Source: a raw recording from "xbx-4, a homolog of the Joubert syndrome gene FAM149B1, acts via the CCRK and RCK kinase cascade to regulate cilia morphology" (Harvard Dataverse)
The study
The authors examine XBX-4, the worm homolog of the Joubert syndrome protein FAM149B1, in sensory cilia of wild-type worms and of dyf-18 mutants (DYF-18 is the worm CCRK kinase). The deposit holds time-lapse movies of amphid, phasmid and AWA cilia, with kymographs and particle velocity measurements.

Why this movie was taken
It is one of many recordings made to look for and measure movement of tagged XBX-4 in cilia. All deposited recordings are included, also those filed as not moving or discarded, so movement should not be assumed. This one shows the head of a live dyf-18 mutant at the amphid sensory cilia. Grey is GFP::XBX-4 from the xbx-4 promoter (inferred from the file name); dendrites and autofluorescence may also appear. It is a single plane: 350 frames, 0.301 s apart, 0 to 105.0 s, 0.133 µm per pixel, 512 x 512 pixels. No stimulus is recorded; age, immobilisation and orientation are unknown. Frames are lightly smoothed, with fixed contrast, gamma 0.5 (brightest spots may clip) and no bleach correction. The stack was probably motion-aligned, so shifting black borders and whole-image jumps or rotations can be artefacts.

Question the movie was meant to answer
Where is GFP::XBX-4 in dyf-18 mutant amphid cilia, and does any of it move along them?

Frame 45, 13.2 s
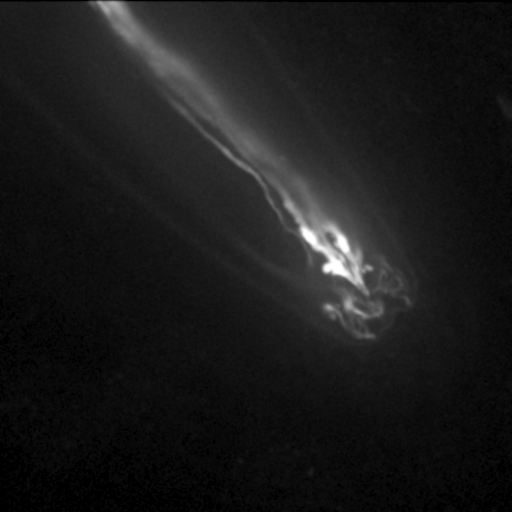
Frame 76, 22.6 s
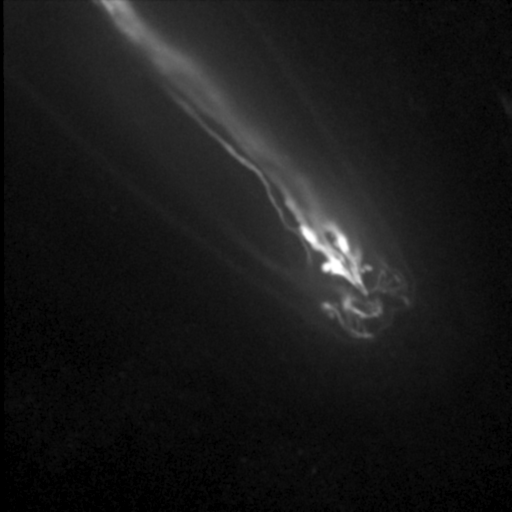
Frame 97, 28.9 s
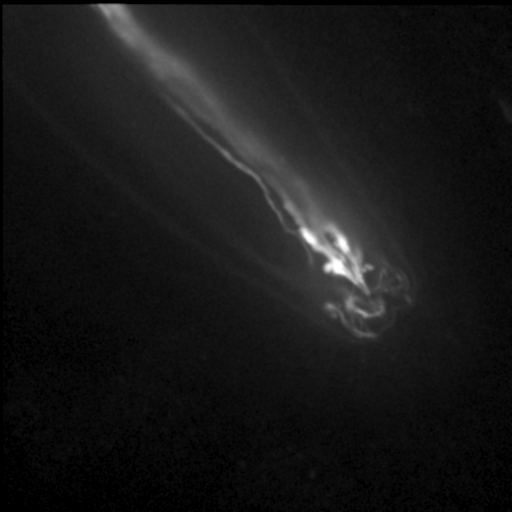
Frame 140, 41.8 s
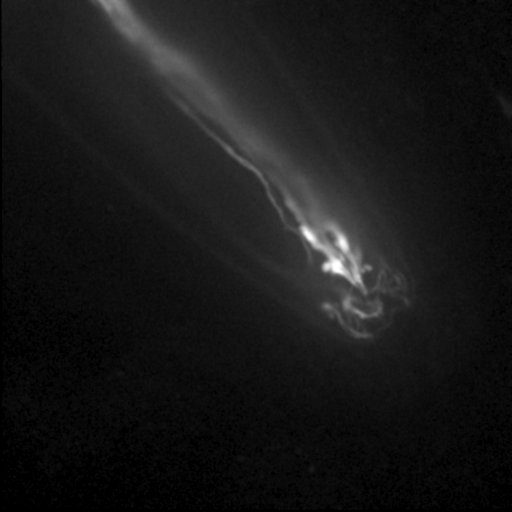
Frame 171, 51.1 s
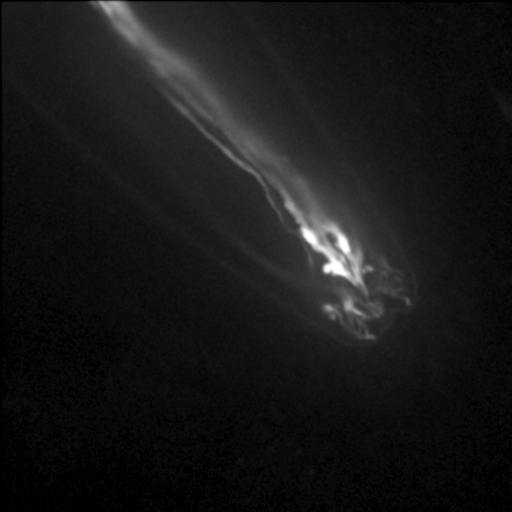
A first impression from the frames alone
Faint XBX-4 patches creep tipward well below wild-type IFT speed. Following every frame gave the earlier notes faint patches, a few percent above their surroundings. They run 2 to 3 µm tipward at about 0.3 to 0.4 µm/s (about 3-11 s and 12-21 s), with a less certain run at 74-80 s. The contact sheets alone cannot show them. Wild-type IFT is faster in both segments, and kinesin-II alone runs at about 0.5 µm/s (cited in the notes). A cargo that rides trains only part of the time, a kinesin-II-dominated slow train, or biased diffusion along a gradient would all look like this. From other work, the DYF-5/DYF-18 kinase pathway affects how the two IFT kinesins are used, so a slow motor state is plausible here. Notes from sibling recordings report similar tracks in one wild type, so dependence on DYF-18 is not shown. Residual head motion remains a real alternative.

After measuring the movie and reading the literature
Slow tipward XBX-4 patches in mutant worm cilia
In one cilium strand of a worm lacking the kinase DYF-18, two faint patches of the protein XBX-4 crept toward the tip at about 0.3 µm per second; one of three other mutant movies shows similar tracks, but head motion is not fully ruled out and no healthy worm gave a usable comparison.

First, what is missing. No usable wild type, no transport marker and no unclipped raw data were available, so neither motor nor dependence on DYF-18 is tested. I did not repeat the motion simulation or widened strip on the second mutant movie, nor correct for the number of paths and windows tried.

Cilia are built by trains of protein carried along microtubules. Here XBX-4, relative of a human Joubert syndrome protein, was imaged in a mutant lacking the kinase DYF-18. Two of the three claimed runs are in the pixels, on one of three strands. Faint patches, 2-4% above local brightness, move tipward at 0.35 and 0.30 µm/s at 3-11 s and 12.5-21 s; unguided scans give 0.24-0.30 µm/s. Direction is clear for run 2 (p=0.0005) and weak for run 1 (p=0.04). The 74-80 s run falls in a head-motion episode and is not supported.

Measurements against it: later windows on the same strand are neutral or reversed. Some control paths give biases of similar size in other windows or at other speeds. Replaying the measured head shear gives no bias at 0.2-0.5 µm/s but a tipward bias at 0.1-0.2, though at a fifth of the contrast. Misregistration edges overlap run 2 in time. Run 1 weakens when the strip is widened and is accompanied by a faint sideways shift; injected patches of 3% were missed. In its favour, run 2 persists in an 8-pixel strip and on both halves of the strand.

Processing could contribute. Alignment can make camera-fixed patterns move: in wild-type 135 the stripes mostly match the frame drift, except in the last window. Here the sampled border moved at most one pixel during the runs, so this is unlikely. Baseline division and spatial filtering shape the flanks of a patch, but surrogates bypass neither motion nor focus artefacts. Gamma was inverted; clipping does not reach this strand's mean values.

Of three other dyf-18 movies, 109 shows several parallel tracks on one of two strands, fading later; 096 is suggestive; 103 is mixed.

My reading is real slow movement at about 60%, head motion the main rival. Published wild-type kinesin-II covers 0.1-0.35 µm/s in the transition zone (PMC11043347), so the speed alone is ordinary. The source deposit holds XBX-4 velocities, but its paper could not be read. What might be new is only that XBX-4 itself moves this slowly in these mutant cilia. Blind comparison with still wild types and an IFT marker would decide.

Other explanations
1) Non-rigid head motion, bending or strand shear (about 25%): 2-4 px shear episodes, residual edges, control-path biases, a slow-band bias in the simulation. Against: simulation neutral at 0.2-0.5 µm/s and small; run 2 survives an 8 px strip. 2) Focus or roll moving the in-focus zone along a tilted cilium (about 12%): single plane, not excluded. Against: two successive same-direction runs, and parallel simultaneous tracks in 109. 3) Chance among many path-by-window tests (few %): run 2's p=0.0005 is the strongest, but run 2 was pre-specified by the first reader, not by a blind scan. 4) Camera-fixed pattern made to move by stack alignment: unlikely here (sampled borders 0-1 px during 2-21 s), but it explains wild-type 135 stripes: drift -0.47/-0.38/-0.23 vs best speed -0.42/-0.40/-0.22 (A) and -0.46/-0.40/-0.22 (B); the last window agrees poorly (-0.24 vs -0.04 and -0.18). 131 agrees early (0.05/0.11 vs 0.04/0.10), not later (0.03/0.05 vs -0.04/-0.12). 5) If movement is real: biased diffusion or membrane flow, or ordinary kinesin-II transport through a transition zone, unrelated to the mutation; none separable here.

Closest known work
Nearest opened: PMC11043347 (passages): wild-type phasmid kinesin-II rises from about 0.1 to 0.35 µm/s across the transition zone (~1 µm). Same speed range; differs in protein, neuron and genotype, and runs here are about 2.4 µm, but the zone is unmarked here. PMC4171540 (passages): says that in dyf-5 mutants the IFT complex travels with kinesin-II, which can enter further; related pathway, not XBX-4. Not opened: PMC1855366 (Burghoorn 2007; tried), whose title says dyf-5 mutation reduces kinesin-2 speed; PMC8692433 (source; tried). Also opened: PMC13126320 (xbx-4 behaviour), PMC5846859 (CDKL-1 and cilium length); neither showed XBX-4 motion in the passages read. Left as possibly new: only that GFP::XBX-4 itself shows such slow runs in dyf-18 amphid cilia, unless the unread source already reports it.

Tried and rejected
Whole-movie kymographs mix signal with motion. Per-frame regression of shift, focus and bleaching kept the diagonals but left residue. First directionality script failed, fixed in a check. Lateral centroid over 3-21 s: +0.26 (p=0.20) at 0.2-0.5 and +0.55 (p=0.07) at 0.1-0.2 µm/s; not significant, but a diagonal beside run 1 is visible, so bending is not excluded for run 1. Wild-type comparison rejected. 103: baseward -0.54 (p for tipward 1.00) then tipward +0.43 (p=0.04) on strand A, so not counted. 096: other strands and later windows mostly null, one window -0.50 at 0.5-0.8 µm/s. Searches found no open XBX-4 velocity.

